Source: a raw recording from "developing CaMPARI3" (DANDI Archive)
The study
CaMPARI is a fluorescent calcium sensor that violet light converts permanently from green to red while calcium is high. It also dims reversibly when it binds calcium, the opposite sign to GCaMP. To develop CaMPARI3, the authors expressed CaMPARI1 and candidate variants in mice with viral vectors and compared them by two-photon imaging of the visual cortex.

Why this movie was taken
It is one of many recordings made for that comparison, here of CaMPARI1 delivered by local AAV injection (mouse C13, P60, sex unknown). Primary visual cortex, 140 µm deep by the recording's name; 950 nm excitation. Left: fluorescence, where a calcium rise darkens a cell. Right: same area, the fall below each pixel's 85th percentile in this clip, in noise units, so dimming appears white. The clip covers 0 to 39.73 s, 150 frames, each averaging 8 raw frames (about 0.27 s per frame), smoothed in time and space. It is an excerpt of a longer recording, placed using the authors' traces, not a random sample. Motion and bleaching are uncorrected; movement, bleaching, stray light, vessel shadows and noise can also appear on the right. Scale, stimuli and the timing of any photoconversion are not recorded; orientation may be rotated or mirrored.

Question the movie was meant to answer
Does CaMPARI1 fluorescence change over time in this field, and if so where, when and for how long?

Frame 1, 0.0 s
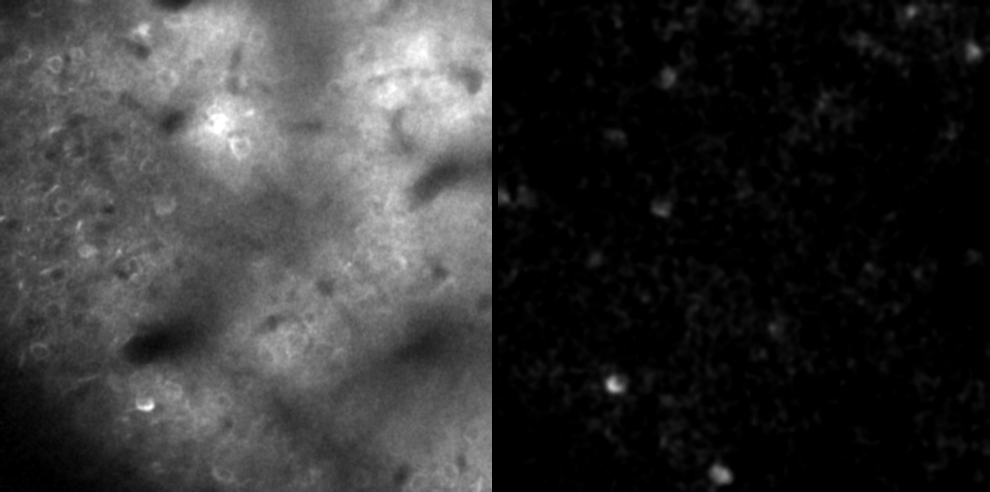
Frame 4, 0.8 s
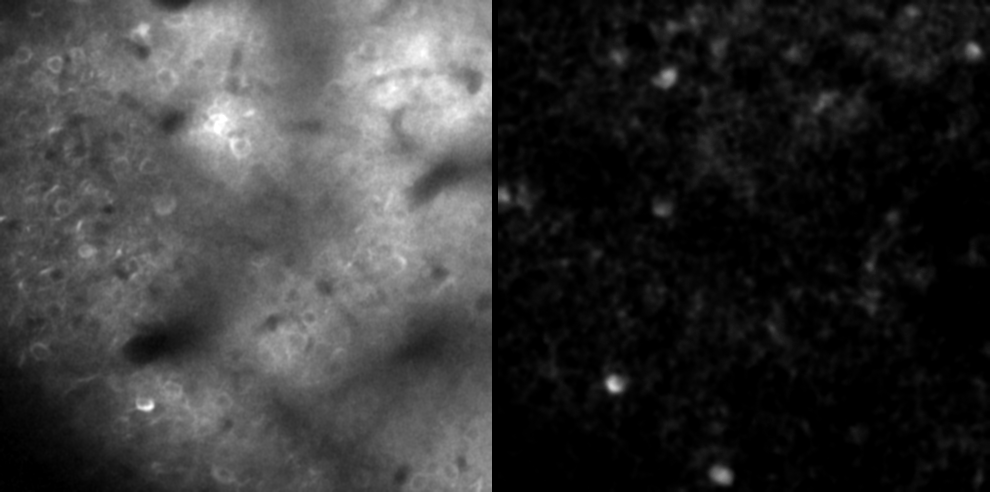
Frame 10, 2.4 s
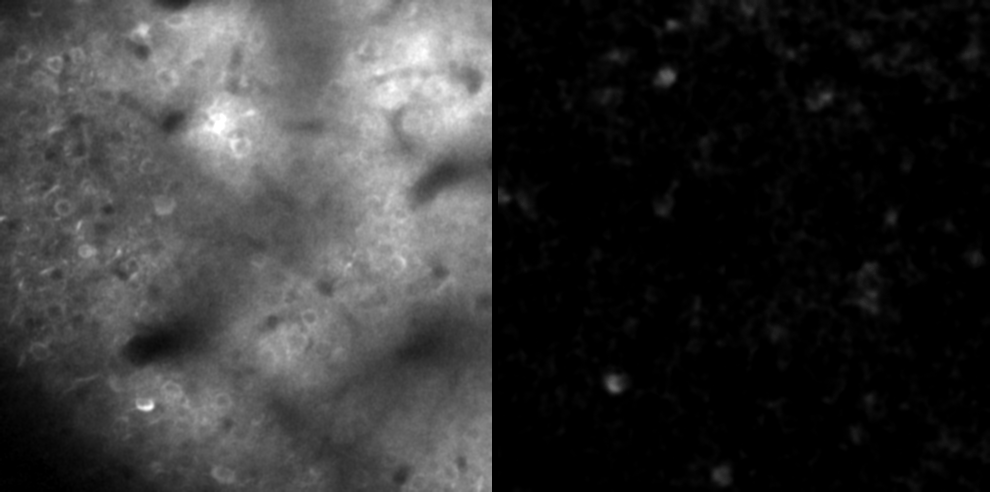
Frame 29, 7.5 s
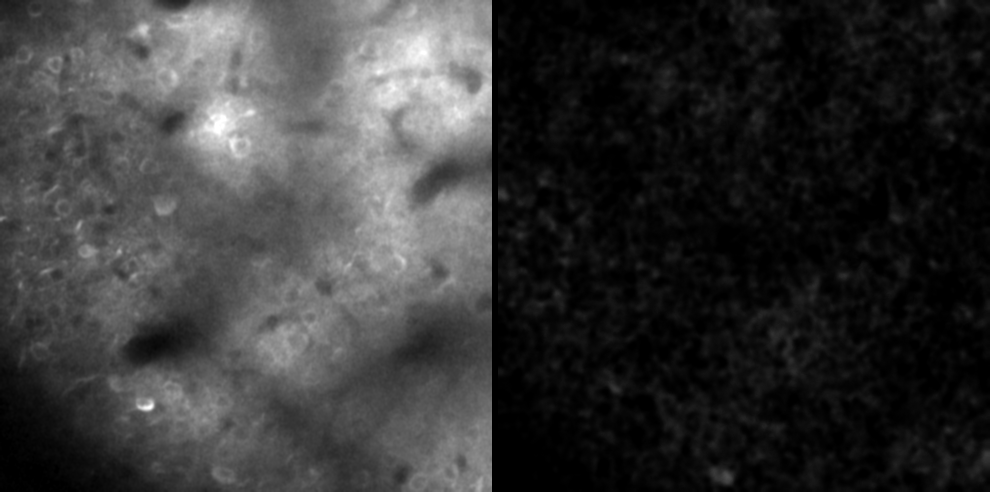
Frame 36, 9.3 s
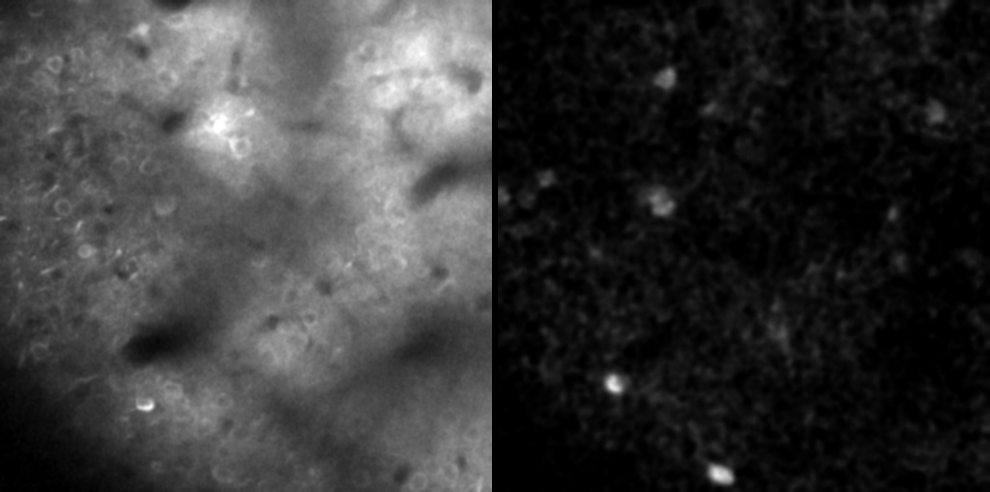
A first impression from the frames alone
Rounds of dimming locked to a roughly 12 s clock, although no stimulus is recorded. Frames: the same somata and the neuropil begin to dim near 7, 19 and 31 s, and the dips present at 0 s fit an earlier round. From the notes: the steepest field-wide falls are at 6.9, 19.2 and 31.2 s, and other recordings of this study show the same phase. Inference: a timed event, probably visual stimulation, drives the cells; a free-running cortical rhythm would not keep phase across recordings. Three complete onsets in one clip cannot prove this alone.

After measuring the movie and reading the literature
Visual cortex dims on a 12-second shared clock
In five of six recordings, from four mouse entries, neurons and surrounding tissue dim together about every 12 seconds at the same time after the file starts, as a standard visual test (4 s moving stripes, 8 s blank) would produce, although the file mentions no stimulus.

What would settle this, a stimulus log, full recording or no-stimulus control, was not available, and one of six recordings does not fit. The common clock is seen; its cause is inferred.

CaMPARI1 darkens when calcium rises, so synchronous dimming means many neurons and processes became active together. In this field it happens in 3 of 3 complete rounds, with steepest falls near 7.1, 19.2 and 31.2 s. The field falls about 3%; named cell bodies fall 10-27%. Only 8 of 33 ROIs exceed the field at every onset; moving the test by 3 or 7-10 s finds none, by other shifts 2 to 8.

On each file's own time axis, 5 of 6 recordings from four subject entries agree: 15 of 15 onsets fit 12.04 s with 0.24 s scatter. A clock fitted to mouse C13 alone predicts 9 of 9 onsets in three other locked recordings within 0.56 s. Recording 353 misses all 3. Random offsets give p = 0.001 without 353, chosen after looking, but p = 0.083 with it, and p = 0.053 when mice are the units. A sine-phase test on all six gives p = 0.001. A free-running rhythm should not share phase between mice, so a timed event is best supported, for these five recordings only.

Could processing make this? Display contrast is fixed, the left panel was used, and 8-frame averaging with 0.4 s smoothing is far shorter than 12 s. Surrogates with the same spectrum do not reproduce the alignment (p = 0.001). Excerpts were chosen for a clear dip, which favours active stretches, but onsets align better in file time (0.992) than clip time (0.775). Sub-pixel shifts correlate with brightness, so movement may add a little; axial motion is untested. Neuropil leads somata by about one frame, unlike blood-flow darkening.

The record names no stimulus. The nearest papers describe CaMPARI1 in V1 with 4 s gratings and 4 or 8 s gray, dimming during the grating, and CaMPARI2 with 4 s gratings and 8 s blank, exactly 12 s. Troughs near 12, 24 and 36 s in movie 330 agree. The response itself is known.

Two corrections: dimming at 0 s includes a fresh fall at 0.4-0.7 s, and 2 of 33 ROIs dim about 6 s late, absent in 90 ROIs elsewhere. What remains is probable trial timing for unlabelled files.

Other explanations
1. Free-running slow cortical or anaesthesia rhythm (about 5%): could make 12 s rounds in one clip and could explain 353, but should not share phase from file start between mice; C13 predicts 9 of 9 onsets elsewhere, 0 of 3 in 353.
2. Another timed event (sound, puff, other display; about 10%, part of the 90%): fits the clock equally; untested. Only the published protocol favours gratings.
3. Laser, light or focus cycle locked to acquisition (about 3%): predicts uniform or additive change. Somata fall up to 27% against about 3% for the field, and two ROIs dim at another phase. Sub-pixel shifts correlate with the signal and axial motion was not measured, so a small part of the field change may be movement.
4. Haemodynamic darkening (about 1% as main cause): should lag; instead neuropil leads four somata by about 0.27 s, one frame. May add to the few-percent field change.
5. Processing or excerpting (about 1%): see full report.

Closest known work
Nearest: PMC9871923 (opened): CaMPARI1 in mouse V1, 950 nm, 30 fps; gratings 4 s then 4 or 8 s gray; fluorescence decreases during the stimulus in some neurons (12.5% tuned). Same sensor, area and sign, compatible timing. Differs: somata scored against a known stimulus.
PMC6202339 (opened): CaMPARI2 in V1, 950 nm, 30 Hz, 4 s gratings and 8 s blank, exactly 12 s. Differs: sensor version.
PMC5519560 (opened): V1 neuropil responds to gratings more reliably than somata. Different indicators, shorter stimuli.
PMC4537103 (opened): late V1 responses after brief flashed gratings, lasting about 2 s. A lead only for the two late cells.
PMC10570384 (not opened; opening only): CaMPARI activity maps in freely moving mice.
Left as new: only the recovery of probable trial timing for these unlabelled files, which is metadata rather than biology.

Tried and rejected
8.03 s trials (sine R2 1-13%; onset concentration 0.184 in the five locked movies). Lateral motion in the main movie (at most 0.2 px). Additive stray light (dimming grows with brightness). Haemodynamic lag. Rescue of 353 by shift correction: failed. The late event in other recordings: not found. Not possible: full-length fold, trigger log, changed trial length, no-stimulus control, axial motion.

